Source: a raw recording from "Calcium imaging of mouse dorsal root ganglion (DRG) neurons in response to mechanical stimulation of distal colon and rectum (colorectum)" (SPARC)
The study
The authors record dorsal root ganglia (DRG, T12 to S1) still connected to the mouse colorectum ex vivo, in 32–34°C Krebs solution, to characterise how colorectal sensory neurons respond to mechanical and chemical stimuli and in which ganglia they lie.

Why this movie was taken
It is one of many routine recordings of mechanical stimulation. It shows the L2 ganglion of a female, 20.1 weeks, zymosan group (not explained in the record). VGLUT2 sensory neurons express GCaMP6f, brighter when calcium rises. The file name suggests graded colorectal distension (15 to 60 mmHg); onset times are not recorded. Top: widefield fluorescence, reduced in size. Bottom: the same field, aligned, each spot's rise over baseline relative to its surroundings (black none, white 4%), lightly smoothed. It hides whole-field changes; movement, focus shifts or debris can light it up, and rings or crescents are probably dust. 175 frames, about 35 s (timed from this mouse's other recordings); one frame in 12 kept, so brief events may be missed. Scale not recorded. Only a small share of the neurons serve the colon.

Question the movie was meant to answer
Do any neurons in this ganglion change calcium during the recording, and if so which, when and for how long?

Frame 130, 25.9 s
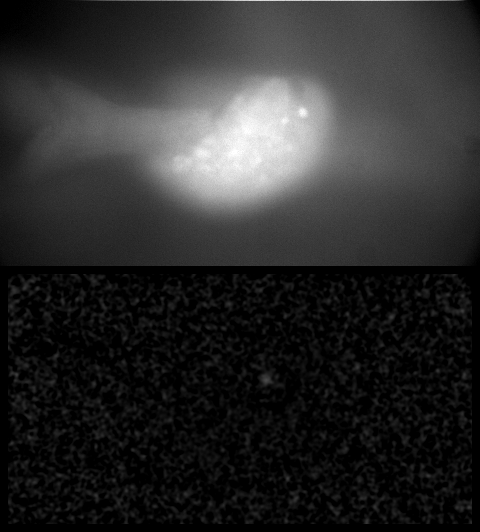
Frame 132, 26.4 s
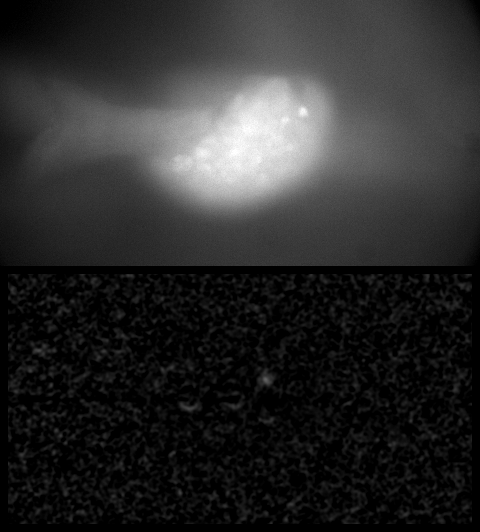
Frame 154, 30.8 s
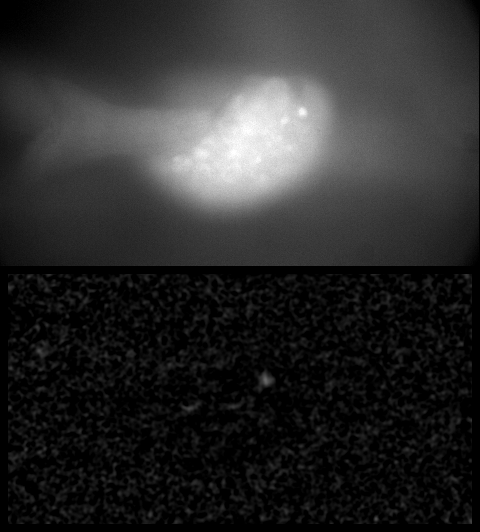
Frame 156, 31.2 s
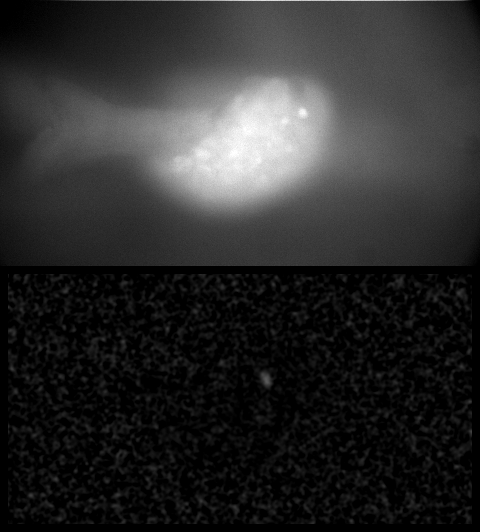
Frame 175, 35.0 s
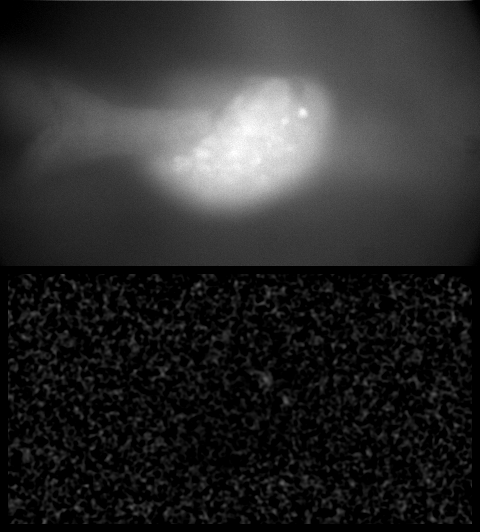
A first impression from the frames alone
One soma-sized site builds up over about a second and holds a calcium plateau for about ten seconds, to the end of the recording. Frames: a compact spot emerges at about 25.1 s, stays in one place at roughly 1–1.4% and is still present at 35.0 s. It keeps its place and strength when the crescents vanish with the field jump near 31 s. Established: GCaMP6f in these somata is reported to return to baseline within one to two seconds after a spike, so ten seconds of signal needs continued calcium entry. Inference: this could be a slowly adapting stretch afferent, ongoing discharge (possibly linked to the zymosan group), or a slow calcium plateau or store release with few spikes. The slow, smooth onset and absence of visible spike-like steps leave the non-spiking options open.

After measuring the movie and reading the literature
One ganglion neuron stays lit ten seconds
In one recording of a mouse sensory ganglion wired to the gut, one cell-sized spot brightened over about a second, apparently in the pause before the last gut stretch, and stayed bright after the tissue moved back, so it does not simply follow the stretch.

Only a few neurons in this ganglion are expected to serve the colon, so a cell that lights up during graded distension is a candidate gut afferent. The question is whether this one follows the stretch. The tests that would settle it (valve log, full-rate trace, nerve block, same-plane repeat) cannot be run here, and the one repeat of distension did not show the event, although its focal plane blurs the site.

The observation holds, for one site and one event. In the raw upper panel a stationary soma-sized spot rises from a 0.2% noise floor to about 1.7% above its surroundings and is still up when the file ends. Three hundred comparison sites never exceeded 0.24%. It appears without any registration or smoothing by us, and before the event the spot barely depends on tissue shift.

No onset times are recorded, but the file carries an indirect clock. The stack is apparently already motion-corrected, so dust fixed to the optics, and blank edges, move when the ganglion is tugged. Two of two L2 distension runs show strong displacements at about 19.6-24.5 and 26.0-31.0 s and weaker motion near 7-11.4 and 13.4-18 s. That fits the group's four 5 s steps, by inference.

On that clock the spot begins between the third and fourth displacements. All ten ROI and registration choices put the start at 24.6-25.0 s, and forcing it to the fourth displacement fits badly. It shows no fall in the four seconds after that displacement ends. This argues against movement and against a simple slowly adapting stretch response. Against my reading, the ganglion creeps about 0.3 px during the pause, and I could not tell recoil from an early pressure rise. A high-threshold response with after-discharge therefore stays at about one in four.

The likeliest account is ordinary: a neuron in a bout of ongoing discharge, its spikes summed by the indicator, as reported for this preparation above 0.5 Hz. Firing is inferred, not seen. The same site may show a weak event at 6.4 s of the same-layer shear movie. Long signals are not special to this cell: another L2 site stayed lit 19 s during shear, and a saline distension movie has sites lit for 14-17 s from its first frame. The zymosan link has no support here. Spontaneous activity in GCaMP-imaged ganglion neurons is already described, including in control animals.

Whether spikes drive the plateau stays open: at five frames per second, in a dim cell, steps would not be seen, and the fluctuation test was mixed. What is left as new is one unrepeated instance of a known kind.

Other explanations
1. High-threshold stretch afferent driven by the last, probably 60 mmHg, step, with after-discharge (about 25%). For: most of the plateau overlaps that step; the slow creep in the pause could be pressure rising before the frame jumps. Against: signal leads the displacement by about 1 s and is undiminished 4 s after. A purely slowly adapting stretch response without after-discharge is unlikely.
2. Off-response to release of the third step, or delayed response to cumulative distension (about 8%). For: starts about 0.3 s after release. Against: 1 of about 4 inferred releases; could be coincidence.
3. Slow calcium plateau or store release with few spikes (about 7%). For: smooth onset, no steps. Against: sampling would hide steps anyway.
4. Movement, focus or dust artefact (about 3%). Against: unchanged through two displacement jumps, weak dependence on shift, null sites flat.
5. Satellite glia or another source (about 2%). VGLUT2-driven expression and compact shape argue against.
Zymosan link: untestable with one mouse; the saline distension movie also has sites lit for 14-17 s, though elevated from its first frame, so possibly decays or drift.

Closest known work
PMC7991386 (opened): nearest. Same rig, same steps, summed GCaMP6f signals; the passages read do not describe activity that precedes or outlasts a step.
PMC6513768 (opened by passages): L5-S1 version; return to baseline in 1-2 s, summation above 0.5 Hz; no activity outlasting distension in the passages returned.
PMC11017743 (opened by passages): in vivo GCaMP6s, L4 DRG; spontaneous transients in inflamed mice, silenced by lidocaine on the nerve, and in 7.9% of neurons in saline controls. Same kind of stimulus-independent activity; differs in indicator, somatic nerve, and minutes-long record.
PMC3791392, PMC6288476, PMC6971316: abstract openings only.
Left as new: one instance of such activity whose timing is off-step in this preparation; no new principle.

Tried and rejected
- Simultaneous cameras for Lyr1_2d and Lyr2_2d: rejected as unlikely. A neuron at (238,187), visible in layer 1 during shear, rises about 6% in Lyr2_2d at 5-10 s but is flat in Lyr1_2d; a brief dimming falls at 5.0 versus about 7 s. They look like separate runs of one programme; jitter correlation was inconclusive.
- Rising top row as tissue drift: rejected, it also rises in shear movies; used only where it vanishes with a frame shift.
- Matching the site to the faint Lyr2 spot at (277,112): rejected, 11 px away though the bright soma registers within 1 px.
- Direction of dust movement, to tell relaxation from early pressure: failed, shifts inconsistent.
- Rhythm in the plateau: marginal, not claimed.
- First registration script failed.

